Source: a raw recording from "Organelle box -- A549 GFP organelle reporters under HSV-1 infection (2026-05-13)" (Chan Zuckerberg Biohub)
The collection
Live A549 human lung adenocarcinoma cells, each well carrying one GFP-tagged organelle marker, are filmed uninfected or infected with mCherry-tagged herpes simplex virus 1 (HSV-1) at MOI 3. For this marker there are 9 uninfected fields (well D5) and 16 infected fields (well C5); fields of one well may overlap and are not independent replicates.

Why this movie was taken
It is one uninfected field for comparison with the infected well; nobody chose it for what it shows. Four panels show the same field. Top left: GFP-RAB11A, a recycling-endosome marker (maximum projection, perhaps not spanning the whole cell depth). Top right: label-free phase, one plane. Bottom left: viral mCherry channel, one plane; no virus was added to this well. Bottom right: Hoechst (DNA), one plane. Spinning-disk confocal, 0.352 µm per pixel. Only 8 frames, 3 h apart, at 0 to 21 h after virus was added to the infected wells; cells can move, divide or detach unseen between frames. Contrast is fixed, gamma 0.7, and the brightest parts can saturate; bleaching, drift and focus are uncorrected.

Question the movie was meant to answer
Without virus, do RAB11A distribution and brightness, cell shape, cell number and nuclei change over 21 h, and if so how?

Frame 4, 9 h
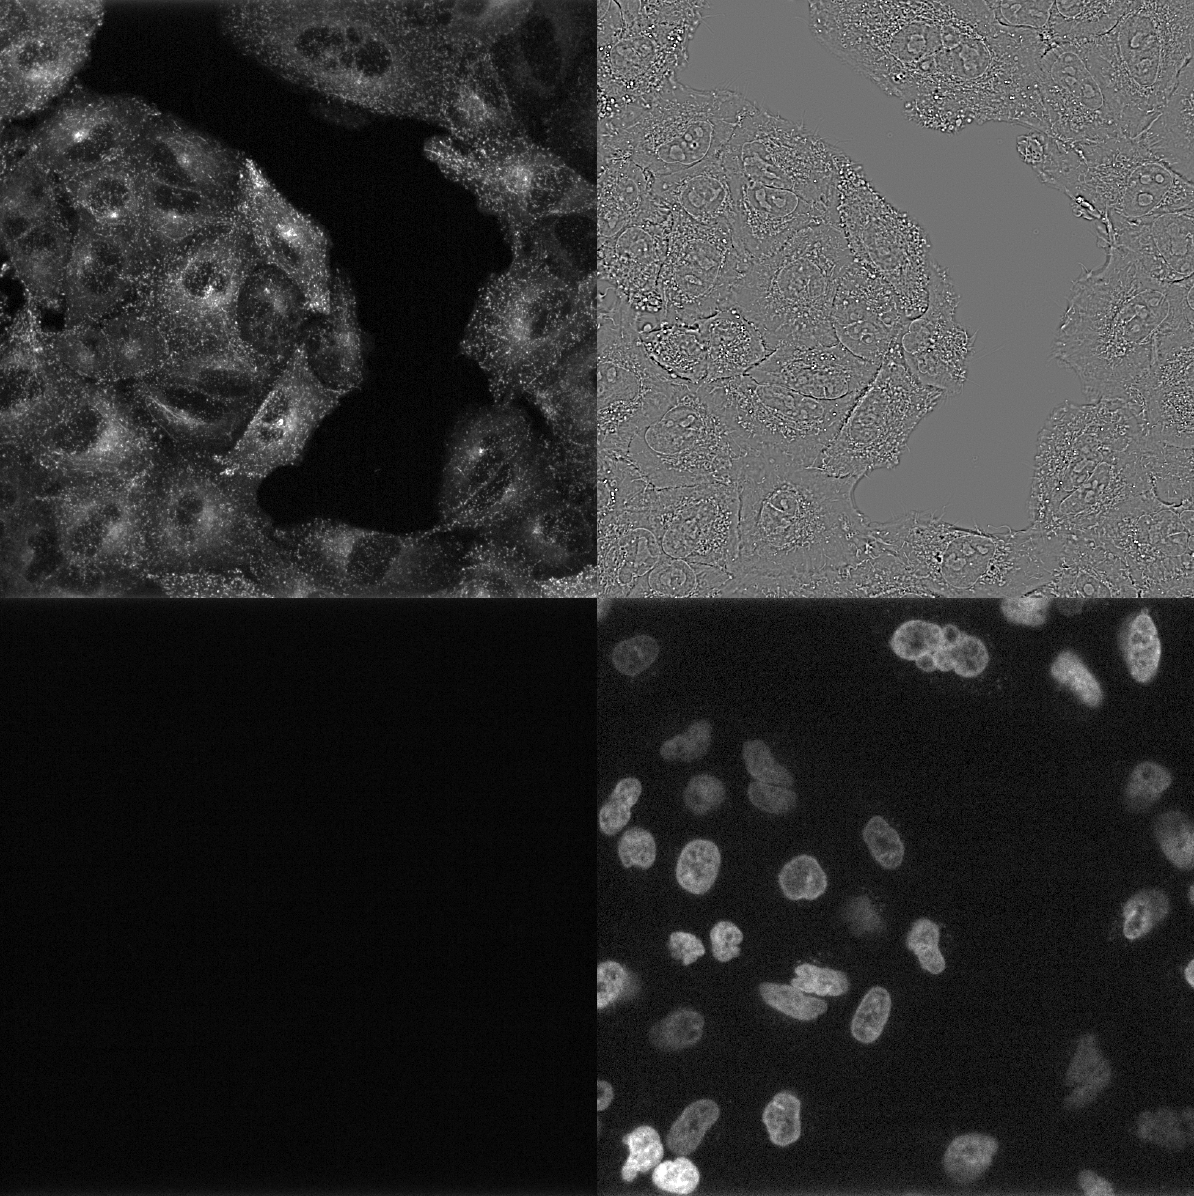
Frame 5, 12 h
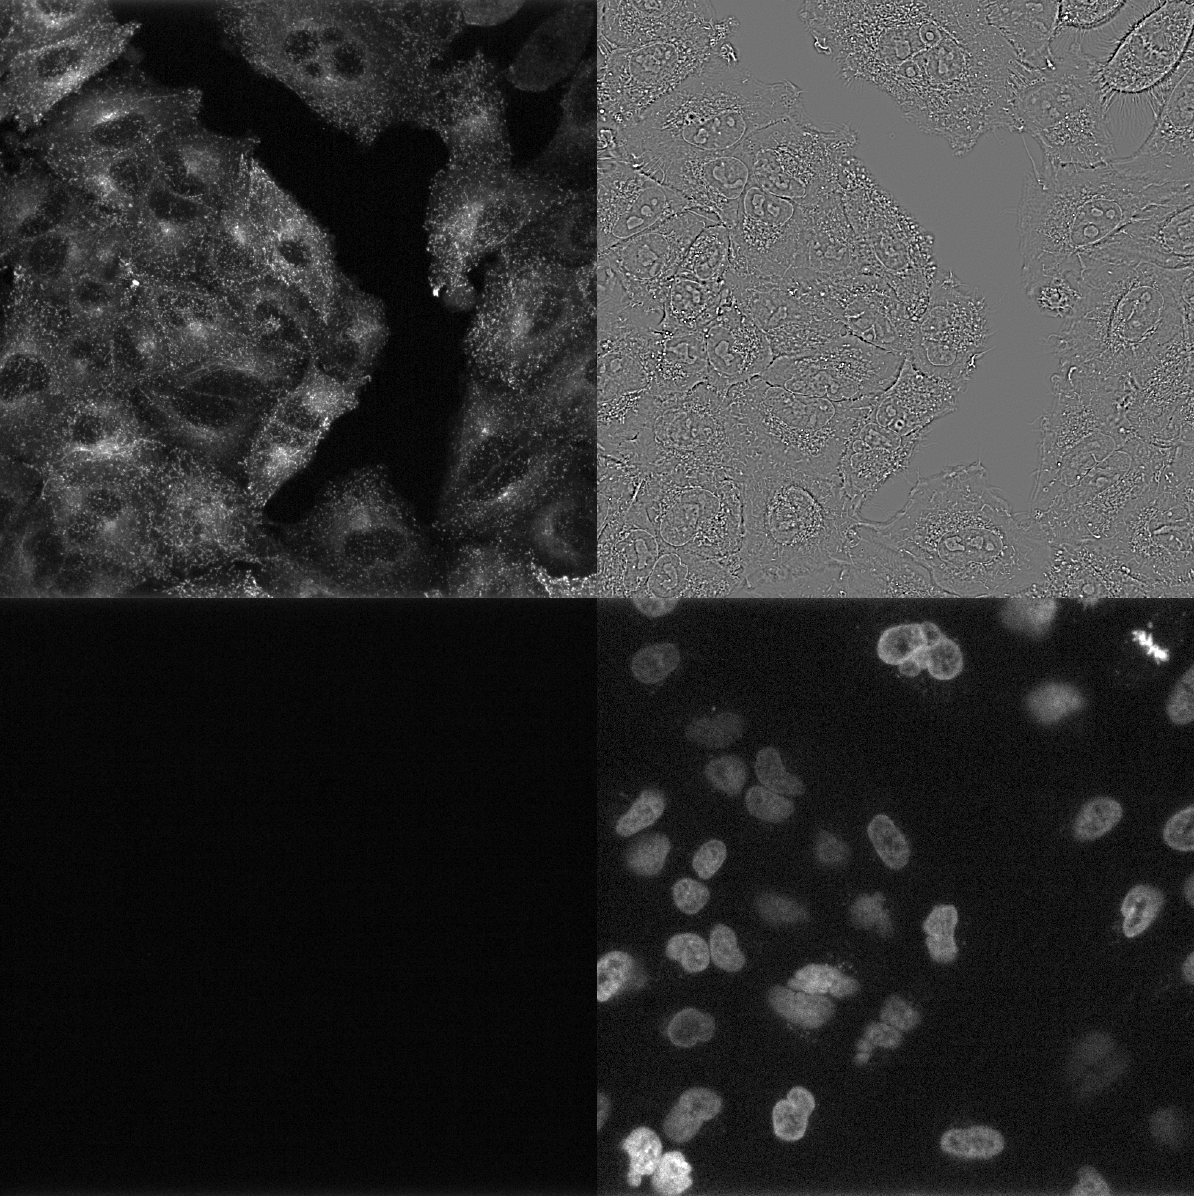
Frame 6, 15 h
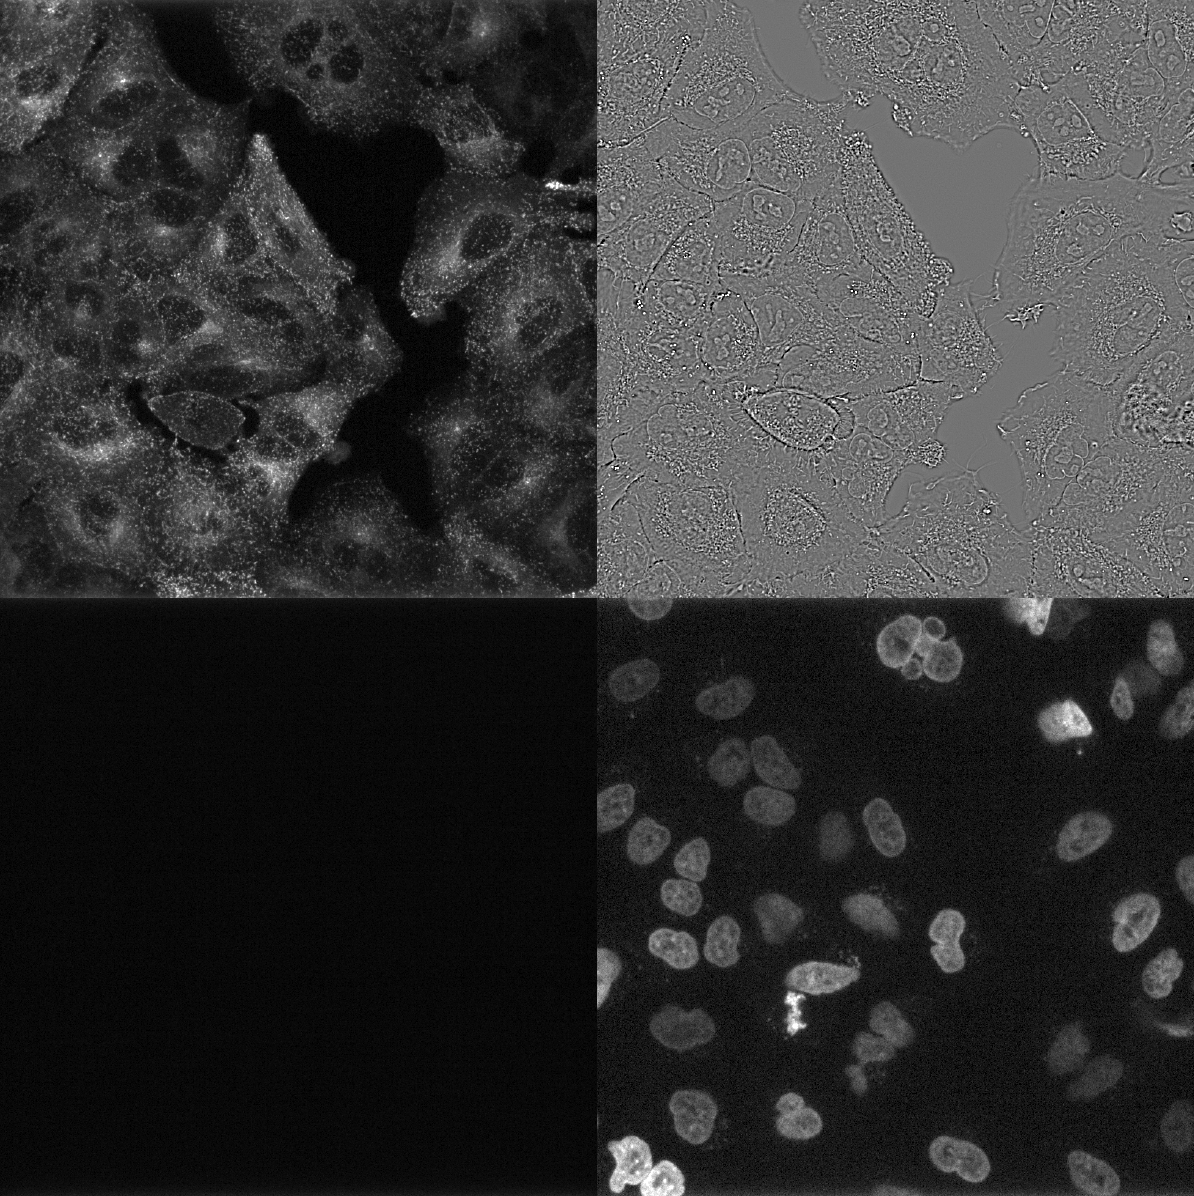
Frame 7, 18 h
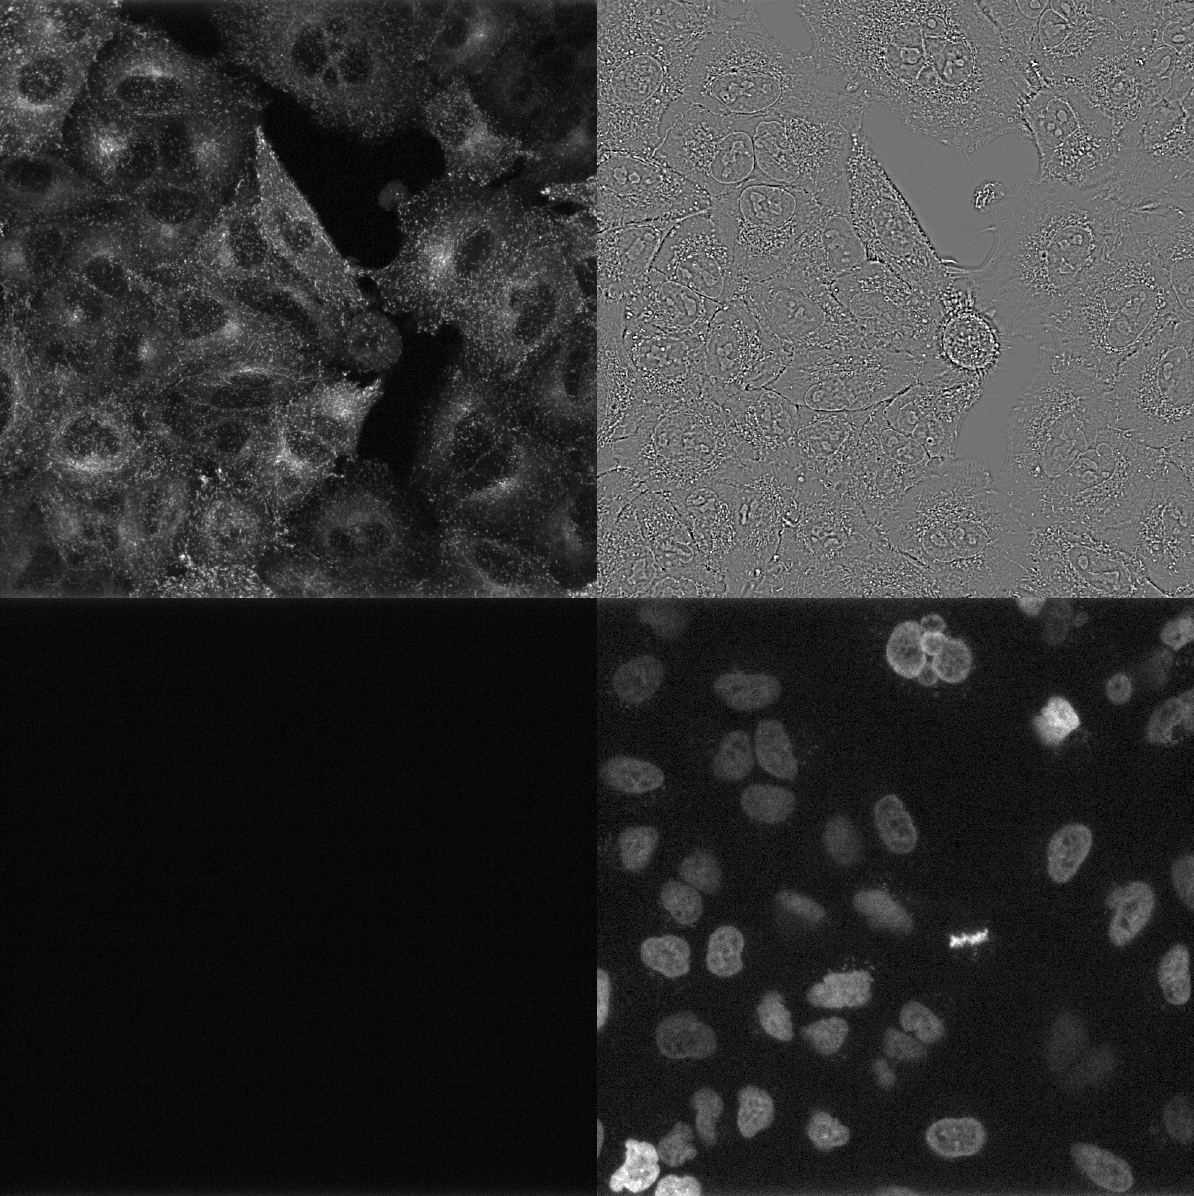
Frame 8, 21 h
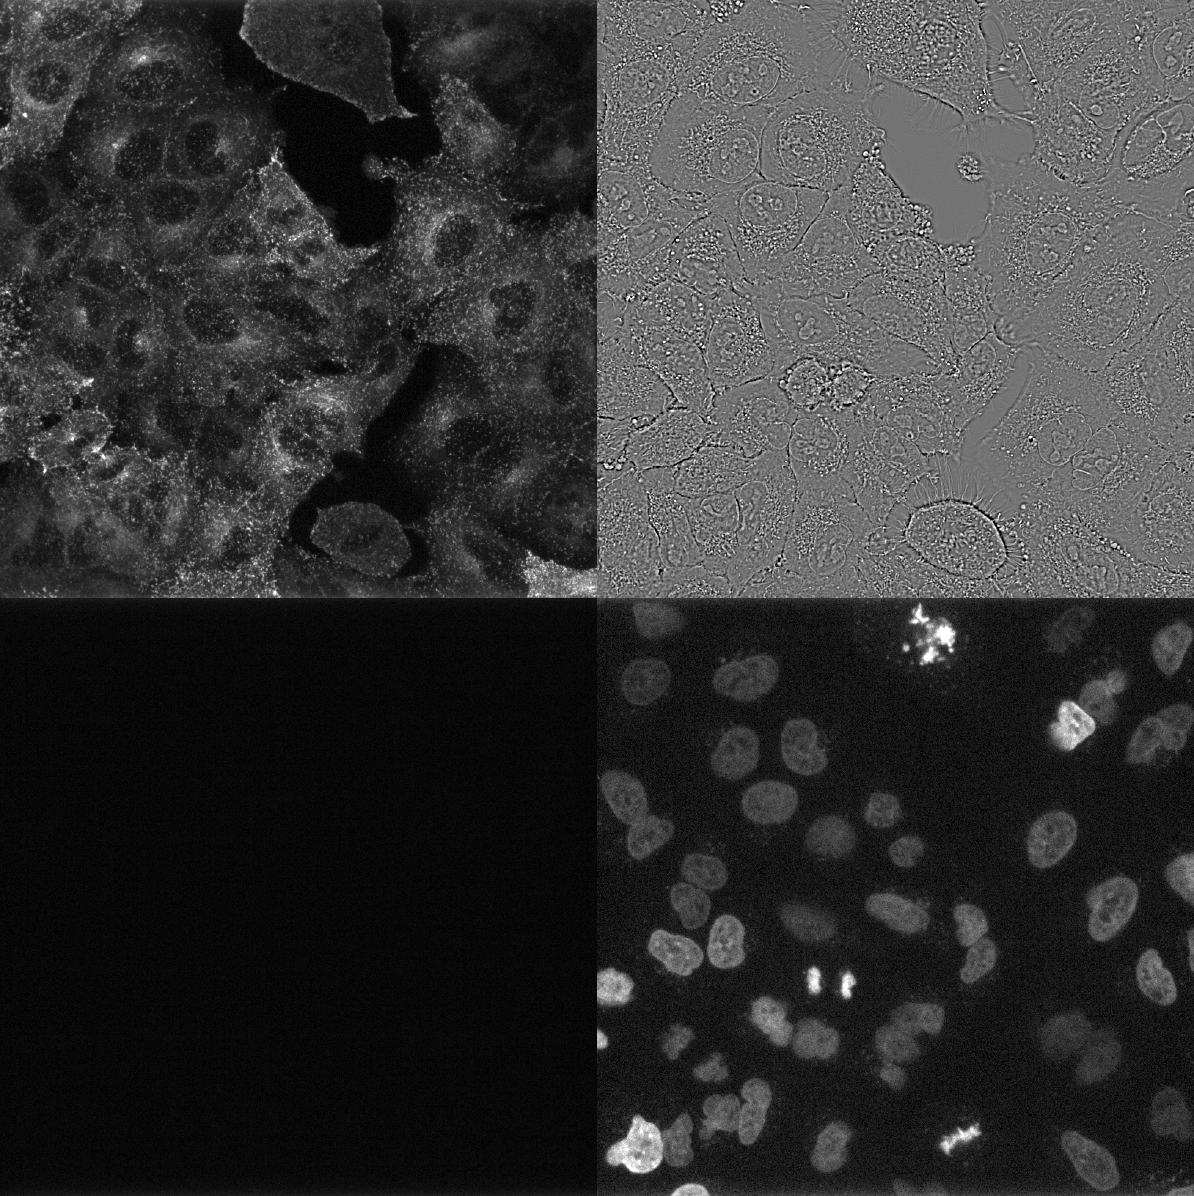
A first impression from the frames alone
Possible birth of a new binucleate or micronucleated cell from a normal-looking elongated nucleus. Frames: one smooth elongated nucleus keeps its place from 0 to 9 h. At 12 h it is replaced by two nuclei with small DNA bodies, and an irregular chain of larger and smaller bodies stays together through 21 h. Other daughter pairs here separate into smoother nuclei within 3 to 6 h. Inference: a division missegregated chromatin or left a bridge, and cytokinesis may have failed. This would show how the state of the upper binucleate cell can arise without virus. RAB11 is needed for abscission in other cells, so any midbody RAB11A here is worth checking, but the frames do not show a link.

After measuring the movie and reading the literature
A dividing cell leaves extra small nuclei
In one uninfected lung cancer cell, a single nucleus was replaced between 9 and 12 h by two nuclei and small extra DNA bodies, more likely two daughters of a faulty division than one new two-nucleus cell, although the images do not settle it.

The test that would settle this finding, a filmed mitosis with a membrane marker, cannot be run on frames 3 h apart. My own border measurement also failed on wider controls. The conclusion is therefore narrower than a proof.

What is seen, in 1 event: a smooth ovoid nucleus of 234 to 255 µm² is present from 0 to 9 h. At 12 h it is replaced by two main nuclei of 132 and 108 µm², with two small bodies of about 27 µm² each beside the lower one; the group persists and grows to 21 h. The observation holds, with one correction: the bodies are beside the lower nucleus only. A mitosis between frames is inferred. Single-plane Hoechst falls 19% from mother to products while neighbours rise 2 to 8%, so DNA balances only roughly.

Did cytokinesis fail? Probably not, but it remains possible (about 20%). In favour of two cells, an unconstrained search finds two RAB11A hubs on opposite outer sides in 4 of 4 later frames, as in the D5_7 sisters seen in anaphase (3 of 3), while the mother has one. By eye, a phase line at 18 h runs between the nuclei to the free edge. Against certainty, the GFP line between the nuclei (ratio 1.72 to 1.96) is matched by tightly apposed nuclei that look like one cell in other fields (1.35 to 2.11). The phase border is no darker than chance dark paths (17% equal or darker). A binucleate cell can have two centrosomes. The maximum projection could make or sharpen the GFP line; it cannot make the Hoechst bodies, which are single-plane.

The small bodies hold 15 to 18% of the group's Hoechst. They lie away from the sister, beyond the lower hub, and no DNA is visible between the two main nuclei. This fits chromatin left near a pole better than a lasting bridge, but the cause is untested, and the bodies may be lobes of the lower nucleus.

A similar outcome follows a seen anaphase in 1 of 3 other control fields (D5_2), and lobed or micronucleated nuclei are visible in 3 of 3. These fields share a well, and no rate was measured. There is no paper for the dataset. The nearest paper opened, PMC2851613, already filmed micronuclei arising straight after mitosis from bridges and detached chromatids; only another example, in untreated A549 cells, is left. RAB11's part in abscission is known (PMC8933627), and nothing here links it to this cell. The useful caution is that neither close nuclei nor a RAB11A line between them is enough to tell two cells from one.

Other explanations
1. Failed cytokinesis, one binucleate cell (first reader): about 20%. For: the nuclei stay tightly apposed for 9 h, and single-cell-looking pairs give equally strong GFP lines. Against: two opposite hubs in 4 of 4 frames and the 18 h phase line to the free edge. A late or incomplete abscission is included here.
2. Neighbour's nucleus moved in: about 3%. The smooth nucleus vanishes and two smaller, dimmer nuclei appear together in its place and grow.
3. Bridge origin of the bodies: about 15%. No DNA is seen between U and L, and the bodies lie on L's far side; a bridge broken before 12 h is possible.
4. Bodies are lobes still joined to L: about 25%. They touch L at 12 h; a waist or gap is seen from 15 h.
5. Apoptotic fragments: under 3%. Bodies dim, present for 9 h, cell spread.
6. Effect of GFP-RAB11A, Hoechst or light: not testable, no untagged or unilluminated control.
7. Display or processing artefact: the nuclear change is seen in Hoechst and phase over four frames, so under 1%. The GFP line is different: a maximum projection can stack cytoplasm above or below the nuclei, and this could produce or sharpen it.

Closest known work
Nearest opened: PMC2851613 (matched passages). HeLa H2B-GFP time-lapse. Same: most micronuclei appear directly after mitosis, from bridges (37%) or detached chromatids (63%), some closer to the pole (Fig 3C), and are kept for up to one cell cycle. Different: HeLa, hydroxyurea, mitosis filmed, many events. Left as new: only one example in untreated GFP-RAB11A A549 cells, with no new mechanism. It cites a 2008 report on spontaneous HeLa micronuclei (its reference 18, not opened).
PMC10035514 (opened, matched passages): misaligned chromosomes form micronuclei less often than lagging or bridge chromosomes; breast cancer.
PMC8933627 (opened, matched passages): RAB11 endosomes at centrosomes before abscission, and more binucleate cells without RAB11A; a perturbation study.
PMC7502055 and PMC9968706 (abstracts): fate of induced micronuclei. PMC9101661 (abstract): polar chromosomes.

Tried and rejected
- GFP line ratio as a test of two cells: at first it seemed to separate the target from the upper binucleate cell and nulls. Rejected after wider controls. Upper binucleate over seven frames: 1.11 to 1.46. D5_7 bright pair 1.55 to 1.95, D5_7 dim pair 1.50 and 2.11, D5_5 pair 1.35 and 1.45, D5_2 trinucleate 1.37 and 1.83. The cell state of these four was judged by eye.
- Hub values forced to one per side: two hubs are guaranteed by that method, so they are not evidence; replaced by an unconstrained search. That search ranks peaks within 80% of the strongest.
- GFP profile width: binucleate control 5.8 µm at 12 h but 1.4 µm at 15 h.
- Phase profiles too noisy; dark-path test not significant.
- Midbody: a refractile ring in phase over or beside U at 12, 18 and 21 h, with no matching GFP structure that I could identify; not called a midbody.
- Growth or fusion of bodies (54 to 77 µm²): not claimed, single plane and overlap.

